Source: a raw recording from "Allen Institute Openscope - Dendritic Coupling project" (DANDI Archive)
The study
Awake head-fixed mice, free to run on a wheel, view Gabor-patch sequences and natural movies; patterns are violated in later sessions. The collection was made to ask whether coupling between apical dendrites and cell bodies depends on how well visual input matches predictions.

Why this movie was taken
It is one of many recordings, from a session without violations. Male mouse 690226 (Cux2-CreERT2;Camk2a-tTA;Ai93, 143 days old), lateromedial visual area; GCaMP6f in layer 2/3 pyramidal neurons brightens when calcium rises with activity. Two planes were recorded simultaneously by two-photon: left, nominal depth 38 µm, aimed at apical dendrites (may include upper somata); right, 167 µm, aimed at cell bodies. A bright cell can ghost at the same spot in the other panel. Blank screen 0 to 9.8 s, then Gabor sequences to 50.1 s (four 0.3 s images, 0.3 s blank, every 1.5 s). Recorded running speed is 0 throughout. Acquired at 9.5 Hz, motion-corrected and denoised; 3 frames averaged per displayed frame (about 0.3 s), so faster changes are blurred. Fixed contrast, set separately per panel, gamma 0.7. Scale not recorded. It is a short excerpt, not chosen for content, and may be uneventful.

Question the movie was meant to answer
Which structures in each plane change brightness, when, and is there any relation to the stimulus or between the two planes?

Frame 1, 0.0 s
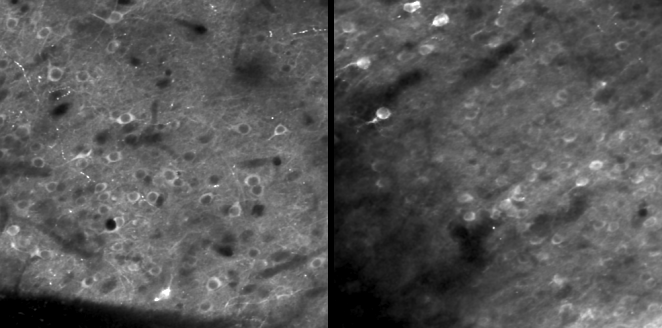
The system is the superficial cortex of a higher visual area. Its layer 2/3 pyramidal neurons receive feedforward visual input largely on basal and proximal dendrites, while feedback from other areas reaches apical tufts near the pia. Somatic spikes and dendritic events both admit calcium, which GCaMP6f reports as a rise within tens to hundreds of milliseconds and a slower decay. The wider study asks how tightly apical dendrites and somata are coupled when input matches or breaks predictions; here, Gabor sequences without violations will follow a blank screen.

Now the mouse is stationary with no patterned stimulus, so any activity would be spontaneous. The nominally apical plane holds many somata, their cytoplasm ringing dark, sensor-poor nuclei, so it samples upper layer 2 cell bodies among fine neuropil, and its signal cannot be read as purely dendritic. Beaded strings there are probably thin dendrites or axons. Blood vessels exclude the sensor and leave dark gaps in both planes.

In the deeper plane most somata are dim rings or crescents, but a few are bright, including a round cell extending a thick process. One frame cannot distinguish high calcium from strong expression, or from sensor entering the nucleus; only changes over time can show firing.

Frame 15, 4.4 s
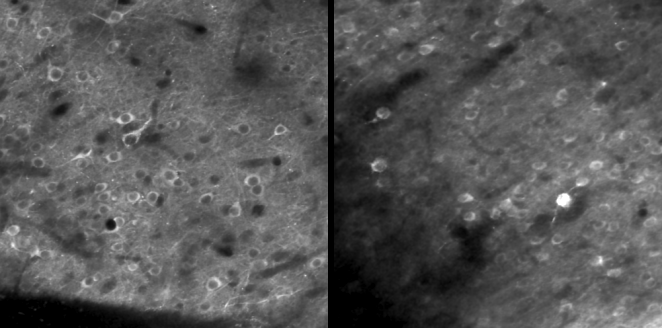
With the screen still blank, individual layer 2/3 neurons fire spontaneously and at different times. In the deeper plane, the round cell with the thick process dims within 0.6 s and partly brightens again by 4.4 s, so its initial brightness was largely calcium rather than fixed expression. An upper neighbour peaks near 1.6 s and then fades. A soma beside a vessel is dark at 2.2 s, lights up by 2.5 s, holds for about a second and flares with its process at 4.4 s, probably a second, stronger burst of spikes.

In the shallow plane, thick dendrites along the dark margin flare at 2.2 s in several separate segments that rise and fall together, probably branches of one neuron. A beaded string winding across the field brightens along its whole length at 0.0 and 2.8 s and dims between, as one axon would. By 4.4 s, a soma and its thick dendrite there are bright together, consistent with a shared calcium event, but at this sampling the frames cannot show which compartment led. Neither 4.4 s flare has a matching bright cell at the same spot in the other plane, arguing against ghosts; no link between planes is evident.

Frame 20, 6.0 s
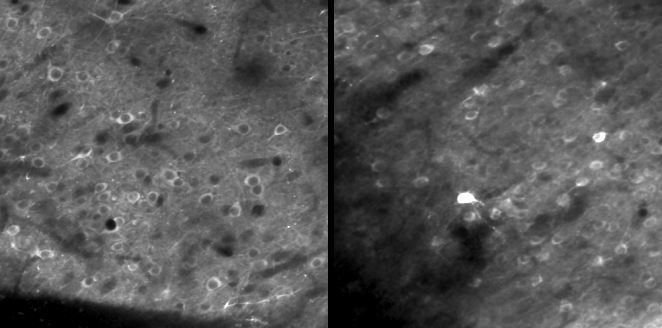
Layer 2/3 neurons keep firing spontaneously under the blank screen, in brief, staggered bursts rather than together. In the deeper plane, the vessel-side soma fades from 5.0 s as its calcium is cleared. A second cell peaks at 5.0 s and a third at 5.4 s, while a neighbour of the third lights up with a thin process. Two more then rise, one of them, still brightening at 6.0 s, with its proximal processes visible, so calcium has probably entered soma and dendrites together during a strong burst.

In the shallow plane, the soma and thick dendrite lose their signal by 5.0 s. The thick dendrites at the dark margin brighten again at 5.0 s, peak across the same separated segments at 5.4 s, more strongly than at 2.2 s, then fade. The repeat in the same segments favours branches of one neuron, though a fixed set of inputs shared by several could look alike. Their time course resembles that of the third deep cell, which was not bright at 2.2 s, so this coincidence does not establish a connection.

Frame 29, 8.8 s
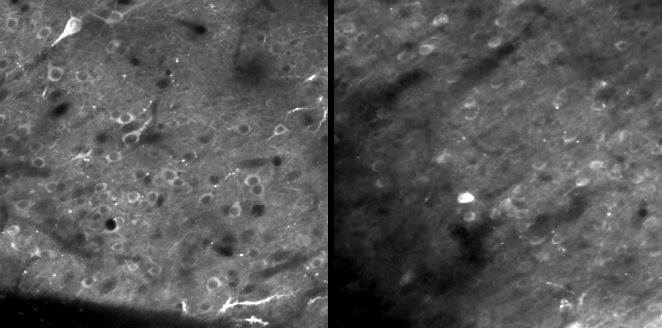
Activity shifts from staggered bursts in single cells to a broader, still spontaneous event that includes dendrites and probable axons, one second before the Gabors begin. In the deeper plane, five somata take turns: one fades after 6.0 s, two peak at 6.3 s, one at 6.9 s and another at 7.6 s. The cell that was still brightening at 6.0 s, a second vessel-side soma beside a dark vessel shadow, stays bright while its processes dim; it dips by 6.9 s and rises again to 7.9 s, so it probably fires repeatedly.

At 7.9 s, a shallow pyramidal neuron starts to fire: its soma and thick tapering dendrite brighten together to a peak at 8.5 s and hold through 8.8 s, suggesting continued spiking. At 8.2 s, several dendritic branches of a neuron at the edge of the deeper plane light up, already weakening by 8.8 s. By 8.5 s puncta, probably boutons, are scattered through both planes, and the shallow soma and thick dendrite bright at 4.4 s are active again. The dendrites at the dark margin now flare more strongly than at 5.4 s. The near-coincidence suggests shared network drive or an internal-state change, but it does not show coupling between one cell's dendrite and soma.

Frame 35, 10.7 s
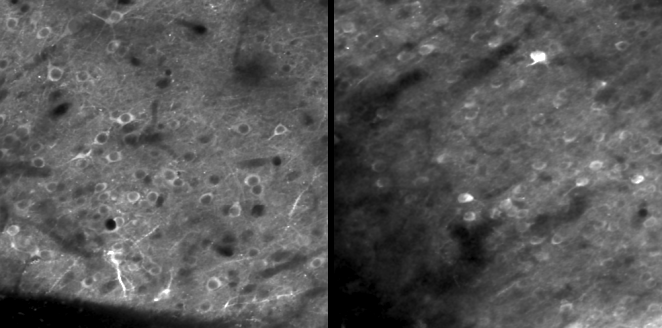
The prestimulus event subsides as the Gabors begin at 9.8 s, without a visible population-wide response. Probable boutons in both planes largely lose their signal by 9.5 s, the shallow pyramidal neuron fades over the same period, and the marginal dendrites hold theirs until 9.5 s before dimming. In the deeper plane, one soma flares at 9.1 s and another rises at 9.5 s, so both started firing before the images.

After onset, a different deep soma and its proximal process brighten at 10.1 s and reach near-maximum display brightness by 10.4 s. This strong burst could be visually driven, but ongoing spontaneous firing makes one presentation inconclusive.

By 10.7 s, previously quiet branching dendrites light up together near the shallow margin, probably from a regenerative dendritic or backpropagating event. They lie far laterally from the deep soma and light up later, so nothing indicates they belong to that neuron.

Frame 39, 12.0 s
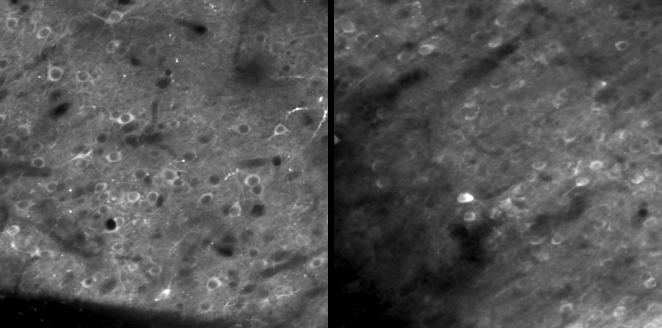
Dendritic and somatic calcium is clearing, and shortly after the second Gabor sequence starts at 11.3 s, probable axons become active. The deep soma that flared at 10.4 s fades through 11.3 s and has not fired again by 12.0 s. It had brightened within 0.6 s of the first onset, so its silence weakens the visual explanation, though adaptation could also cause it.

In the shallow plane, the branching dendrites peak at 11.0 s, then fade almost completely by 12.0 s. Their thin side branches dim first, probably because small branches clear calcium quickly or began with less signal. A nearby thick marginal structure, perhaps a soma and dendrite, stays bright through 11.3 s before fading. At 11.0 s a deep soma with a long oblique process also peaks, and the process runs toward a point beneath that marginal structure. Nothing in the shallow plane brightens over the deep soma, so it is not a ghost. Dendrite–soma coupling in one neuron is possible, but the marginal structure was brighter than average at 0.0 s with the deep soma silent, so it is not established.

By 12.0 s, scattered probable boutons and branched strands at the lateral edge brighten. Similar activity before the stimulus makes visual drive uncertain. The vessel-side soma brightens again too.

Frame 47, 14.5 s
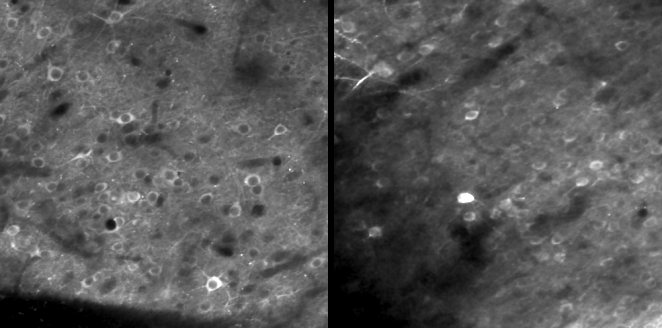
Layer 2/3 neurons continue to fire in strong, staggered bursts that fill soma and dendrites with calcium, still without a population-wide response. The vessel-side neuron builds up from 12.0 s and by 12.6 s lights several dendrites radiating from its soma, probably as spikes backpropagate into them. The third Gabor sequence starts at 12.8 s, after the rise was under way, so it did not start this burst. Its dendrites dim by 13.6 s while the soma stays near the display limit.

A shallow soma lying almost directly above brightens over the same seconds, with its own peaks near 13.2 and 14.2 s. It has a separate dark nucleus and rises while the deep soma is already declining, and the deep soma's equally bright burst at 6.0 s left only a trace there, so this is mainly a second neuron firing rather than a ghost. Two somata cannot be one cell's dendrite and soma, but they may share input.

Around 14.2 s, another deep neuron's branching dendrites appear with a hazy soma, probably lying slightly out of plane. They are so close to the fourth onset at 14.3 s that cause cannot be assigned. By 14.5 s, a shallow pyramidal soma flares with its proximal dendrites and two deep somata brighten, which could be visually driven or coincidental. The shallow flare leaves only a faint trace at the same deep spot, as slight crosstalk would. The earlier probable axons have largely quieted.

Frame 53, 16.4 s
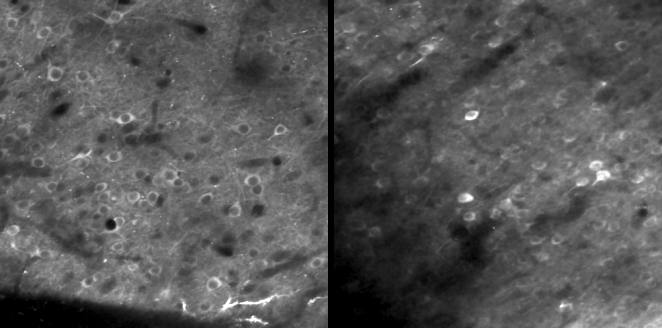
Firing passes between neurons again, and the largest calcium event is now in shallow dendrites. The shallow pyramidal neuron peaks at 14.8 s, then its dendrites and soma clear. In the deeper plane, a clustered soma flares with its process at 14.8 s, fades from 15.4 s and fires again at 16.4 s, while the vessel-side soma dims gradually as its calcium finally clears. A soma above it fires twice: it dips at 15.1 s, is bright again by 15.4 s and fills two proximal dendrites by 15.8 s. That second rise precedes the fifth Gabor onset at 15.8 s, so the onset did not start it.

The marginal dendrites appear at 16.1 s and flare by 16.4 s across the same segments that lit at 2.2, 5.4 and 8.8 s under the blank screen. Such a strong signal probably reflects regenerative dendritic calcium or backpropagated spikes in one neuron, and those earlier events show that it needs no stimulus. In the deeper plane only a small spot, much smaller than a soma, brightens at 16.4 s beneath the thickest part of these dendrites. The deep soma there does not fill, so a ghost of the intense dendrites is likelier than soma–dendrite coupling.

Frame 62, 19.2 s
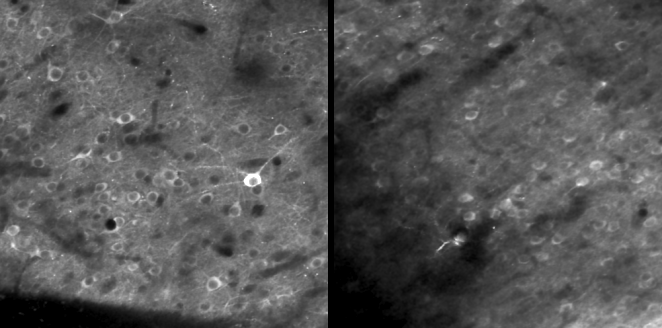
Calcium clears from the large marginal dendritic event, and two new neuron-scale events follow. The shallow dendrites are still bright at 17.0 s, fade through 17.6 s and are nearly gone by 18.3 s. The small deep spot beneath them has lost about half its signal by 17.0 s; the brightest parts of the dendrites are beyond the display range, so this apparent lead is compatible with a ghost. The deep cells that were bright at 16.4 s also fade. Meanwhile a beaded strand in the upper part of the shallow plane, probably an axon, brightens twice, at 17.0–17.3 and 18.3–18.6 s.

In the deeper plane, a clustered soma flashes at 17.3 s and a branched process beside a vessel's shadow rises to a first peak at 17.6 s. The process falls only to about two-thirds by 18.3 s, is turning up again at 18.6 s and peaks at 19.2 s, with a neighbouring soma-like body clearest then. The 17.3 s onset could have driven the first rise, but the second begins at or before the 18.8 s onset, so stimulus locking is weak.

At 18.9 s, a shallow pyramidal neuron fires, and by 19.2 s calcium fills its soma and radiating dendrites, probably through backpropagating spikes. A deep soma near the same spot does not brighten with it, so neither ghosting nor coupling between planes is evident.

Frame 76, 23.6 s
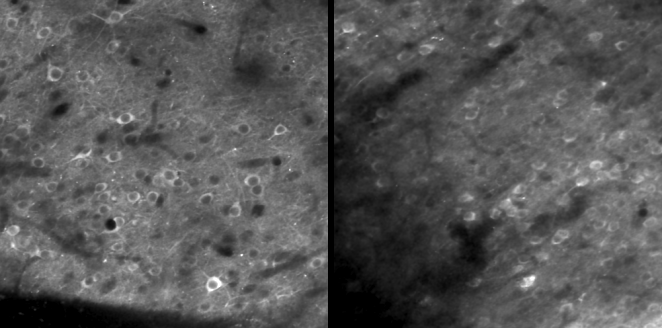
Different layer 2/3 neurons take over the firing, with the clearest deep-plane overlap at 20.8 s. The deep neuron whose branching dendrites lit at 14.2 s fills its hazy soma and branches again, and several other somata are bright with it, 0.5 s after the eighth onset at 20.3 s. That onset may have driven some of these cells, but the hazy soma was already rising at 19.5–19.9 s and a vessel-side cell with a process peaked at 20.5 s and was fading. Two of the somata stay bright or strengthen at 21.4 s while the dendrites clear. The branched process that had flared near two earlier onsets is nearly gone at 20.8 s, which weakens the case that it was visually driven.

Other deep somata follow: a round one at 22.1 s, a bright one at 22.4 s, clustered ones at 23.0 s and a further group at 23.6 s. Changing Gabor content could select different cells, but so could ongoing spontaneous activity.

In the shallow plane, the earlier pyramidal neuron loses its dendritic signal before its soma dims. The one that had flared at 14.8 s fills its soma and dendrites at 21.4 s, partly refires at 22.1–22.4 s, fades by 23.0 s and brightens again at 23.6 s, probably with renewed spiking. The deep soma flaring nearby at 23.6 s was dark during that neuron's stronger 21.4 s event, arguing against both ghosting and consistent coupling.

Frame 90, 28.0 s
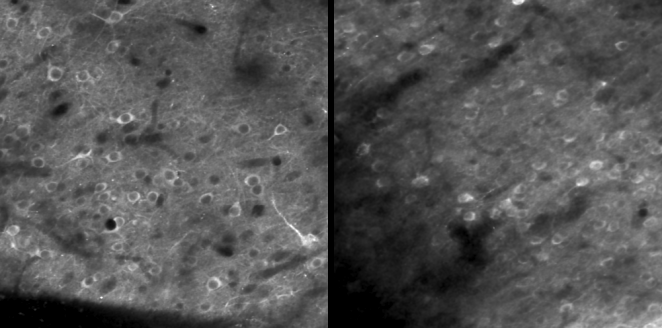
Layer 2/3 neurons continue to fire in turn, with strong bursts at different times in the two planes. The shallow pyramidal neuron that was brightening again at 23.6 s fills its soma and several dendrites by 24.3 s, probably as spikes backpropagate. Its dendrites lose their signal by 25.2 s, ahead of the soma. The nearby deep soma is already fading as that neuron peaks, further evidence against ghosting and tight coupling.

In the deeper plane, a soma with fine branches reaches the display limit at 24.3 s, then clears gradually. Another flares at 25.8 s and is dim by 26.5 s. Each is bright 1.0 s after an onset, but they are different cells, so this is not a repeated response.

After a lull at 26.5 s, two deep somata flare, at 26.8 and 27.1 s; the first is the cell that flared at 23.6 s. A shallow soma flares briefly at 27.4 s. By 28.0 s, a soma and long, thick dendrite brighten in the shallow plane without a deep counterpart, while several deep somata elsewhere also rise. The shallow rise is already under way in the 27.7 s frame, which leaves the 27.8 s onset almost no time to have caused it.

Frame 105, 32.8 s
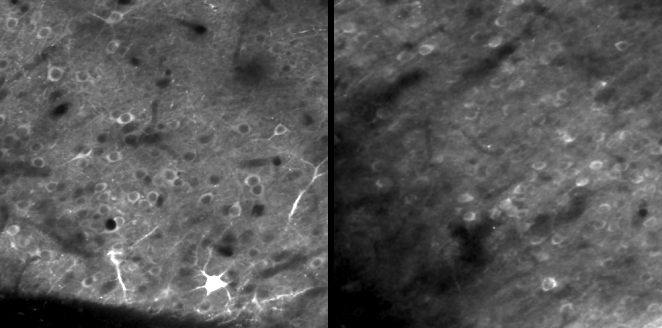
Shallow layer 2 shifts from probable axonal activity to strong, shared activation of a soma and several dendrites. The soma and thick dendrite bright at 28.0 s are quiet by 29.0 s. A beaded strand lights at 29.3 s; scattered probable boutons, the winding beaded axon and marginal dendrites follow at 29.6 s and mostly fade by 31.2 s. The axon had fired along the same path under the blank screen, so the 29.3 s onset need not have driven it. Deep somata keep taking turns: two flare at 28.7 s with a thin process, several at 29.9–30.6 s, one with a process at 31.2–31.5 s and others at 32.1 s.

At 32.5 s a shallow pyramidal neuron, at rest at 32.1 s, begins to fire; by 32.8 s it has saturated its soma and lit its radiating dendrites, probably through a spike burst that backpropagates. Separate dendrites on either side and at the margin light one frame later than its soma. Those on either side had lit together at 10.7–11.0 s without this neuron, so they are not its branches; they probably belong to another cell, and shared input or a state change could have recruited both. The 32.3 s onset could contribute, but earlier ones produced nothing like this. A deep ring brightens at the same spot as the soma. Fainter copies appeared there during the neuron's 14.8 and 21.4 s flares, so ghosting is the likeliest reading, rather than soma–dendrite coupling.

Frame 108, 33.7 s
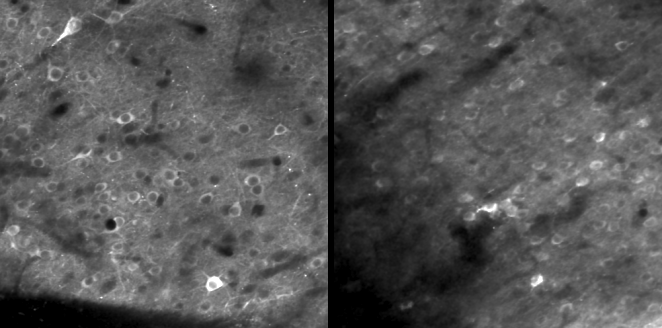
The shared shallow event ends as calcium clears from its dendrites, while other neurons begin to fire. The separate dendrites on either side hold their signal through 33.1 s, then fade together by 33.7 s. The saturated pyramidal neuron loses its fine branches first; its soma is slower, and its dark nucleus becomes visible again only by 33.7 s. Thin dendrites probably clear calcium faster because they have more membrane for their volume.

The deep ring at the same spot dims by 33.1 s. Saturation hides any matching early decay in the shallow soma, so ghosting remains plausible but unproven. By 33.4 s an adjacent deep soma fires instead, and a deep cluster lights up beside the vessel shadow, its brightest part shifting to an irregular soma and process by 33.7 s.

A distant shallow pyramidal neuron also fills its soma and tapering dendrite from 33.4 s. These rises precede the 33.8 s onset, so it did not trigger them; late images in the previous sequence could have contributed.

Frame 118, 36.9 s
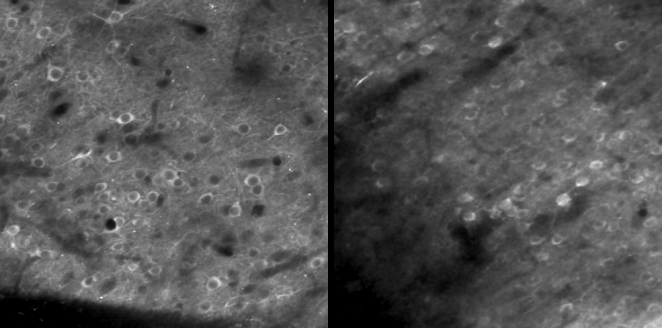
Shallow layer 2 falls quiet while individual deep neurons keep firing in turn. In the shallow plane, the pyramidal neuron with the tapering dendrite loses its signal from both compartments by 34.4 s, suggesting a brief burst. The previously saturated soma clears more slowly, down to a dim ring by about 35.0 s. The adjacent deep soma fades over the same second, still at about a third of its peak at 34.4 s. Its decay alone would not exclude a ghost, but it lies beside the shallow soma rather than under it and rose at 33.4 s while that soma was not brightening, so it is a separate cell.

In the deeper plane, the cluster beside the vessel shadow brightens once more at 34.4 s and clears by 35.9 s. A soma next to an upper vessel flares at 34.7 s, as an oblique process elsewhere, probably a dendrite, peaks. The process is gone by 35.9 s, but the soma decays over about 2 s. Another deep soma brightens at 34.4 s, rests, then rises again from 36.6 s to a peak at 36.9 s. It skips the 35.3 s onset and its second rise starts before the 36.8 s onset, so stimulus locking is unsupported. Other oblique processes flash from 35.9 s without clear shallow partners.

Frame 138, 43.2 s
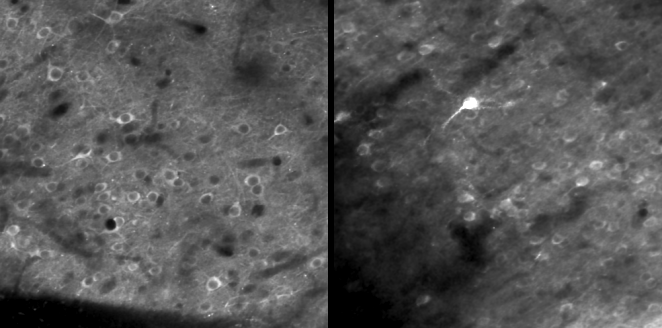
A deep layer 2/3 neuron produces one of the strongest somatic events so far. It is at rest at 42.2 s, bright by 42.9 s, and by 43.2 s its soma is saturated, with calcium in a thick tapering process and several thin beaded branches, as expected when a spike burst backpropagates. Only a faint copy, roughly a tenth as strong at most, appears at the same spot in the shallow plane, as slight crosstalk would give; no shallow soma or dendrite fires there, so there is no evidence of coupling between planes.

Deep neurons otherwise keep taking turns. The soma next to an upper vessel fires again at 38.4–38.8 s. Three near the left-hand vessel peak together at 38.8 s, one with a process, and are dim by 41.0 s. Two of them brighten again at 43.2 s while the third stays dim, so they probably share input that does not recruit a fixed group. These events follow the 38.3 and 42.8 s onsets, but neither cell is bright at 42.2 s, after the 41.3 s onset, so consistent visual drive is unsupported.

In the shallow plane, the pyramidal neuron that burst at 32.8 s is moderately bright from 40.0 to 41.0 s, then fades. Marginal dendrites and an upper beaded strand light at 41.9 s and dim before the deep burst is seen.

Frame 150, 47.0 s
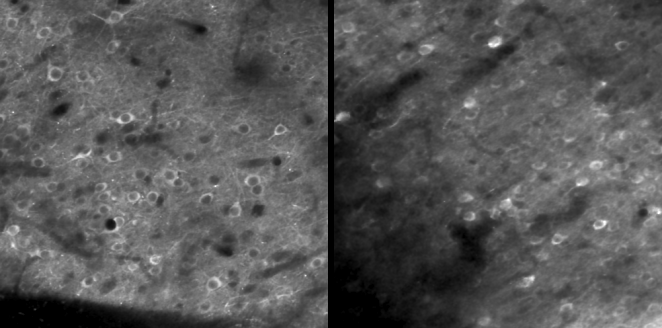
Calcium clears from the strongly activated deep neuron, one compartment at a time, while others fire in brief turns. Its thin beaded branches lose their signal by 43.8 s and its thick process fades more gradually, while the soma still holds about a quarter of its peak 3 s later. This again fits faster clearance in thin dendrites, though they probably also began with less signal and later spikes could prolong the somatic decay.

At 43.8 s, two deep somata flare; the cell near the vessel shadow peaks slightly later and higher than the other, and both have lost most of their signal by 44.8 s. A third, irregular soma with short processes flares at 44.4 s. In the shallow plane, a small group of branches near the margin flashes at 43.8–44.1 s. A beaded strand, probably an axon, starts to brighten in the 44.1 s frame, peaks with scattered puncta at 44.4 s and is nearly gone by 45.7 s. Its start is at or before the 44.3 s onset, so that onset is unlikely to have driven it.

The branched process beside the vessel shadow, active at 33.7–34.4 s, flashes again at 45.4 s, before the 45.8 s onset. The soma beside an upper vessel rises from 45.7 s and then stays bright. Several other deep somata follow by 47.0 s, without clear shallow partners.

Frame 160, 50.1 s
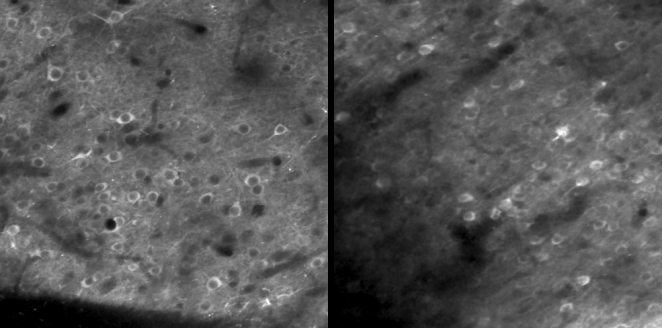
Shallow layer 2 briefly recruits a probable axon and a pyramidal neuron, then deeper somata take over the firing. By 47.3 s, beads along the winding path that was active at 29.9 s light up together, peaking at 47.6 s, as expected if spikes invade successive boutons of one axon. By 47.6 s a shallow soma far from them, the pyramidal neuron that burst at 32.8 s, is saturated, with calcium in its proximal dendrites. The beads are mostly gone by 48.5 s, while the soma stays nearly level until 48.9 s and then loses half its signal in one frame, its dark nucleus showing again by 49.2 s. Such a plateau points to repeated spiking rather than slow clearance. The beads were already rising as the 47.3 s onset arrived, so it is unlikely to have driven them; the soma's rise follows it, but visual drive remains unproven. The soma has no matching deep flare.

Two deep somata flare at 48.5 s. Another is already rising then and saturates by 49.2 s, so the 48.8 s onset did not start it, and one more flares at 49.8 s. As the Gabors end at 50.1 s, the irregular cell of 44.4 s, dark at 49.5 s, lights its soma and short processes, probably through a spike burst. Shallow marginal dendrites brighten simultaneously elsewhere, without evidence of coupling.

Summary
Layer 2/3 pyramidal neurons in this higher visual area fire sparsely and in turn, and GCaMP6f reports each burst as a fast calcium rise and a slower decay. Under the blank screen (0–9.8 s), somata already fire at staggered times, and a broader event around 7.9–8.8 s recruits shallow neurons, marginal dendrites and probable boutons in both planes. During the Gabors, this turn-taking continues without a population-wide response. Strong bursts fill soma and dendrites together, probably as spikes backpropagate: in the shallow plane at 19.2, 24.3 and 32.8 s, and in the deeper plane at 12.6 and 43.2 s. Shallow dendrites near the margin also light up without a clear soma, in two recurring sets: one at 2.2, 5.4, 8.8, 16.4 and 29.6 s, the other at 10.7 and 32.8 s. At 32.8 s the second set is active with a shallow pyramidal neuron, suggesting shared input or a state change. One winding beaded strand, probably an axon, brightens along its whole length at 0.0, 2.8, 8.8, 14.8, 29.9 and 47.6 s. At any one moment most cells are dim rings.

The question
The movie answers partly. Which structures change, and when, is clear: shallow somata, dendrites and probable axons (10.7, 19.2 and 33.7 s), and deep somata with short processes (10.7, 33.7 and 50.1 s). A relation to the stimulus is not shown. Activity precedes the Gabors and is no greater during them, several rises begin before an onset, neither plane brightens reliably in step with the 1.5 s cycle, and no active site in either plane rises strongly after more than 5 of 26 onsets; selective responses to particular images could still be missed. Coupling between planes is also not shown. Strong events usually leave at most a faint copy at the same spot in the other plane, as slight crosstalk would, and the matching ring at 32.8 s is probably such a ghost. Two coincidences are not ghosts: a deep soma whose process runs toward a shallow structure active at the same time (11.0 s), and a shallow and a deep soma lying one above the other and active together (12.3–15.4 s). Each happens once so clearly that chance or shared input explains it as well as a link. Joint activity of soma and dendrite is clear only within single planes.

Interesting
1. Thin dendrites lose their signal before the soma (23.6, 33.7 and 43.8 s). Their larger membrane-to-volume ratio could speed calcium clearance, but smaller starting signals, somatic saturation and continued spiking also contribute. The observation is fairly certain, the cause less so. Fitting decay constants to unsaturated, full-rate traces would test it.

2. Beads along one winding path brighten together on six occasions, two of them before any Gabor at 2.8 and 8.8 s, and distant parts of the path rise and fall almost identically. This suggests that spikes invade successive boutons of a single local or labelled long-range axon. An axonal identity is likely but unproven. Such signals could contaminate "dendritic" regions of interest. Tracing in a volume stack, or a bouton marker such as synaptophysin, would test it.

3. Widely separated shallow dendrites activate as fixed sets while the mouse is stationary. Segments of the marginal set follow each other closely through every event (2.2 to 16.4 s), most simply because they are branches of one neuron. The set at 10.7 and 32.8 s is less tightly matched and could be one tuft or several cells sharing feedback input, so confidence there is low. Reconstructing branches in a volume stack would separate these; comparing events with pupil size across the session, then silencing feedback axons, could test the source.

